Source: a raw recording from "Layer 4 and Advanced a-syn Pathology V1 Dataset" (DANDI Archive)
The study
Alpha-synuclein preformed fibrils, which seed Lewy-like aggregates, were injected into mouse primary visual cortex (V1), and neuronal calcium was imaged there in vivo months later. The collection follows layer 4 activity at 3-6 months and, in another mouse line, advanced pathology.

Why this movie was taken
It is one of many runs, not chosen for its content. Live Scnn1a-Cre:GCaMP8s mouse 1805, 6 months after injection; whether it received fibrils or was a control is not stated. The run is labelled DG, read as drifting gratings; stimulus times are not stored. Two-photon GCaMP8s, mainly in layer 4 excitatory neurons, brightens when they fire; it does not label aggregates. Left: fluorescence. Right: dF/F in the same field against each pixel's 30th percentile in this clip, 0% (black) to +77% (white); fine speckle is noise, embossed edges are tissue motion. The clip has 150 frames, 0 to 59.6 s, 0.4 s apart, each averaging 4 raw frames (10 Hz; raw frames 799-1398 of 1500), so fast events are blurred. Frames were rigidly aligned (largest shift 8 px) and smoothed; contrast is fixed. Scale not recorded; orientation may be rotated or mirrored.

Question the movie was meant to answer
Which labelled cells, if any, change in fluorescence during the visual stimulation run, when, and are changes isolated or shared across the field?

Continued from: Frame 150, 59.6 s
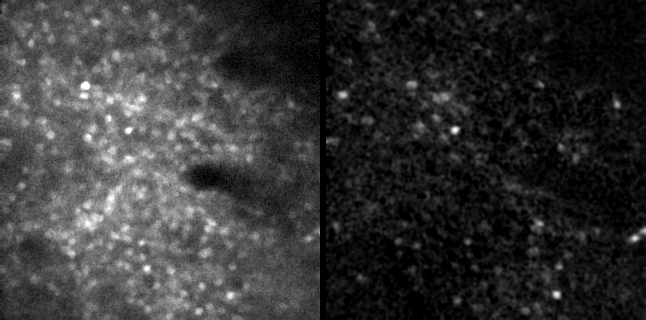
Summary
Layer 4 excitatory neurons in V1 combine thalamic visual input with recurrent excitation, while local inhibition is known to limit which cells fire. Their spikes admit calcium, which brightens GCaMP8s. Here activity rotated through small, scattered groups, while most somata stayed near baseline. Three neurons were already active at 0.0 s and faded on separate schedules. Small groups then alternated. A soma left of the central vessel-like gap, first active near 7.2 s, saturated at 18.0-18.4 s, probably through a strong burst. Several separated cells rose together at 20.4-20.8 s. After a lull around 26 s, the broadest coactivation peaked at 30.4-30.8 s, then broke up unevenly as a mostly left-sided set switched on from 32.0 to 33.6 s. More cells joined at 34.8-37.6 s, though motion was worst then. A left-side pair and a soma near the gap surged at 43.2 s. Others persisted from 55.2 s to the end. Staggered offsets suggest that tuning, adaptation or inhibition set each cell's duration, even where input was possibly shared.

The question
The movie answers this partly. It clearly shows that a changing minority of labelled neurons rise and fall: isolated cells at 0.0 and 18.4 s, a near-synchronous set at 20.4-20.8 s, the broadest set at 30.4-30.8 s, and different members at 41.2 and 55.2 s. Many neurons return in several episodes. Most changes are local and staggered, with occasional partial sharing. Only the 30.4-30.8 s episode clearly exceeds chance alignment: 38-39 of 226 candidate sites were active at once, against at most about 31-32 in 95% of trials with shuffled timing. Field-wide neuropil swings are less secure, because they brighten most labelled tissue roughly in proportion, extend over the vessel gap and also occur in other mice, including one in a spontaneous run. Real motion blur is clearest at 12.4, 24.8, 32.8 and 36.4 s. Contact between somata can also mix signals. Without stimulus times, no response can be tied to a grating, and without treatment identity, nothing can be said about synuclein.

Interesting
1. A lower adjacent pair and a cell near the lower-left margin were active together around 33.2-34.8 s and again at 39.6-40.0 s, and their traces correlate at about 0.7, against a median of 0.04 between sites. A separate left-side pair surged together at 43.2 s, yet its lower member had fired around 15-20 s, apparently without the upper. Shared tuning or recurrent coupling is possible, since similarly responding V1 neurons are preferentially connected [PMC11981947]. Confidence is low to moderate, because episodes are few and signals may mix. Correlations across the full run and targeted optogenetic stimulation would test this.

2. Some neurons held strong signals for seconds, including the lower-field soma from 32.8 to 36.0 s, the left-side pair's upper member from 43.2 to 46.4 s and the soma above the gap from 55.2 s onward. Sustained spiking is likely, but its cause is unknown; prolonged visual drive, recurrent excitation or altered excitability could explain it. Stimulus-aligned imaging, cell-attached recording and comparison with known controls would help.

3. The broad coactivation near 30.4 s followed a lull and outlasted the neuropil fall at 31.2 s. It could reflect arousal or a shared visual drive. Confidence is moderate to high that the coactivation is real and low about its cause. Pupil and locomotion tracking, with blank-screen periods, would separate these.

